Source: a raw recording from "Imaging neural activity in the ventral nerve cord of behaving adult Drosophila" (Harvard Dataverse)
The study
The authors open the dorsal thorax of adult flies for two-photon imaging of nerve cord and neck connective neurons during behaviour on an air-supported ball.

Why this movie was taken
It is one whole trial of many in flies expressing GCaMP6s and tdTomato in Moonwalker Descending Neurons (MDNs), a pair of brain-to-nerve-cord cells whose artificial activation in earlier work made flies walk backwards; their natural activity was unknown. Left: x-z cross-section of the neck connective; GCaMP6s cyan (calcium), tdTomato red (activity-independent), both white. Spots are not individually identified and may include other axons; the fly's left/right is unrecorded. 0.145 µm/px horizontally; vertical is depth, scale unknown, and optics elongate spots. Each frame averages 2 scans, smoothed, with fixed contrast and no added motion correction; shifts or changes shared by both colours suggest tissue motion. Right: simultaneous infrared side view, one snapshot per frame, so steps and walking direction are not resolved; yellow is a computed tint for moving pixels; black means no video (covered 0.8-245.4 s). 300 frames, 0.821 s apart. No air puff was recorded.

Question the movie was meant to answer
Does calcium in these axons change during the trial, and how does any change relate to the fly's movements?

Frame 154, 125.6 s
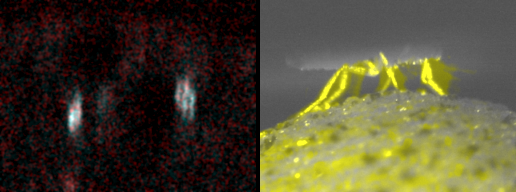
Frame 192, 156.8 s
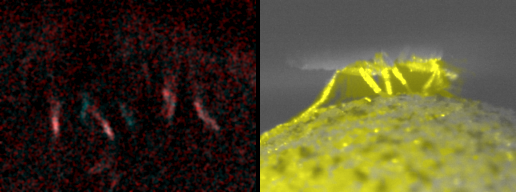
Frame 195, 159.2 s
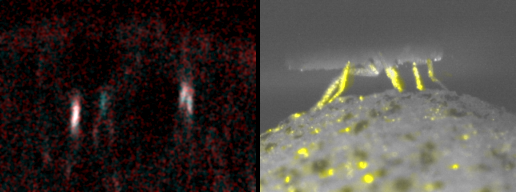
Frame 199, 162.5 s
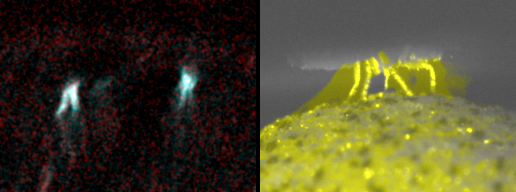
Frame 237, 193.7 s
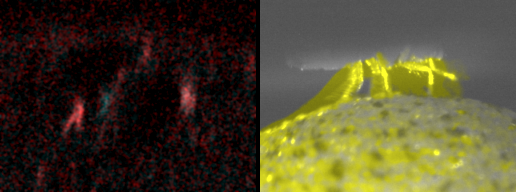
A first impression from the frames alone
Run, momentary halt, then restart with high calcium: the best candidate for a spontaneous reversal. Frames: the fly drives the ball fast with low calcium at 157.6-158.4 s and almost stops at 159.2 s as the ratio nearly doubles. It then moves strongly while GCaMP6s climbs to a peak at 161.7 s. At the longer standstills calcium instead falls after the stop. Inference: this order is what a switch from forward to backward walking would look like, but the frames do not resolve direction. A turn or a restart is also possible.

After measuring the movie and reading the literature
Calcium surges as a running fly briefly stops
In one event, a fly on a ball almost stopped for less than a second and moved again while calcium in neck nerve fibres linked to backward walking more than tripled, but these images cannot show whether it then walked backwards.

First, what could not be tested: the reader's idea needs the sign of ball rotation before and after the pause. Neither the ball sensor nor the original-rate video is available, and no substitute that I tried gave a reliable sign.

Moonwalker Descending Neurons make flies walk backwards when artificially activated. At 159 s in this trial the observation itself is real, as one event. With the ball moving fast, the green/red ratio in both lateral profiles is about 0.42. In one 0.82-s frame ball motion drops about seven-fold and the ratio is already 0.78. The ball moves again in the next frame while the ratio climbs to 1.55 at 161.7 s, then decays over about 5 s. A red-only mask gives the same course, peaking at 1.43. Green rises 4.5-5 times while red changes at most 1.5 times, so this is calcium and not tissue motion. Two-scan averaging could blur which came first by about a frame. The step ranks first to fourth in the trial, depending on the measure. Movement weakens as calcium peaks.

Direction stays open. In the near-still frame ball specks leave a tail on the image left. If made during the restart, with the head at left as I infer from rear-leg rubbing, it would mean backward movement. Ordinary forward arrivals leave the same tail. I had argued that its tilt pointed to the restart; a fuller test does not support that, and shows the method attributes known stops and starts poorly. Fast trails before and after the halt have no readable sign.

The pattern is not general. A clear calcium step accompanies 4 of 30 brief halts, all four in fly 2 (4 of 17) and none in the other two flies (0 of 13). Only 6 of 46 calcium onsets lie within a frame of a brief halt. The one nominal association (1439, p=0.04) would not survive correction for four movies. Calcium falls in 3 of 3 longer standstills here, as the reader said, but not at every standstill elsewhere.

The source paper, the nearest work that I opened, already states that bilateral events in this line precede brief backward walking on average. A halt followed by a reversal would be an instance of that. I rate reversal about 40%, a forward restart, turn or coincidence about 33%, and a pause-related signal about 20%. What remains is one well-measured halt-plus-calcium event, with direction and cause untested.

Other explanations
A. Forward restart, turn or sideways step, with a calcium event coinciding by chance or for another reason (about 33%). For: 40 of 46 calcium onsets are not at brief halts and 26 of 30 brief halts lack a clear step. Against: this step ranks 1st-4th in the trial and starts in one of its deepest brief halts.
B. Calcium tied to pausing or slowing itself (about 20%). For: in both fly-2 trials the ratio is higher when still (1.01 and 1.00, 15 and 18 frames) than moving (0.61), and in fly 1 (1.30, 66 frames, against 0.43), though fly 1's value comes from two long standstills and its three others are low. Against: fly 3 is lower when still (0.33 against 0.43, 10 frames); calcium falls in 3 of 3 standstills here; in this event it keeps rising after the halt.
C. Tissue motion, focus, gain, masking or averaging (under 3%). Red changes at most 1.5x, both sides agree, and a red-only mask gives the same rise. Averaging 2 scans and one video window per 0.82 s could shift the order of halt and calcium onset by about a frame, but cannot make a rise lasting several frames.
D. Leg pushdown, reported for MANs (under 5%): no six-leg extension evident in snapshots, but one snapshot per frame could miss it.

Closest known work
Nearest: PMC6197219 (opened; source paper): same line and recordings, bilateral MDN events averaged before brief backward walking. Differs: no halt described in the text read. Left as new: only the description of one halt-plus-calcium event, whose direction is unknown.
PMC7710706 (opened at passages): MDN drives the change from forward to backward walking; circuit and manipulation work, not natural activity.
PMC9605690 (opened at passages): descending populations in the connective; backward walking scarce and brief, not analysed.
PMC13001486 (opened at passages; preprint): abstract says synchronous MDN activity is needed to initiate backward walking; bilateral rise here is compatible; no comparable event in passages read.
PMC6097840 (abstract only): larval MDNs activate backward and inhibit forward locomotion.
PMC11446846 (abstract only): halting in adult flies, by other described mechanisms.

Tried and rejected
1. Tracking the ball between snapshots: works only when slow or still; across 194-195 and 195-196 correlation is 0.12 and 0.23.
2. Speck-trail asymmetry from the decoded tint, against unrelated moving frames: recovers the last slow drift at known stops (z=-4.1 at frame 17, -3.7 at 148), but 194 and 196 give z=0.6 and 0.3. The asymmetry in a check was a shared bias.
3. 2D speck-to-trail maps: only the slow tail in 195 is visible. The rightward start 215-216 (+34 px) was also flat, so no result here means lack of sensitivity.
4. Trail tilt: withdrawn. Single-strip agreement with the restart did not hold over all strips. Known arrivals matched their preceding frame well in 2 of 6 (null fraction 0.07, 0.05), others 0.25, 0.33, 0.89, 0.95; known departures 0.14, 0.36, 0.83. Frame 195: 0.55 against 194, 0.66 against 196, 0.30 against 197.
5. Bead spacing in 194 by eye: not used; step-cycle speed changes could give it.
6. 'Halts trigger calcium': not significant in 3 of 4 movies; mean minimum motion near onsets does not differ from chance in any (p=0.18-0.91).

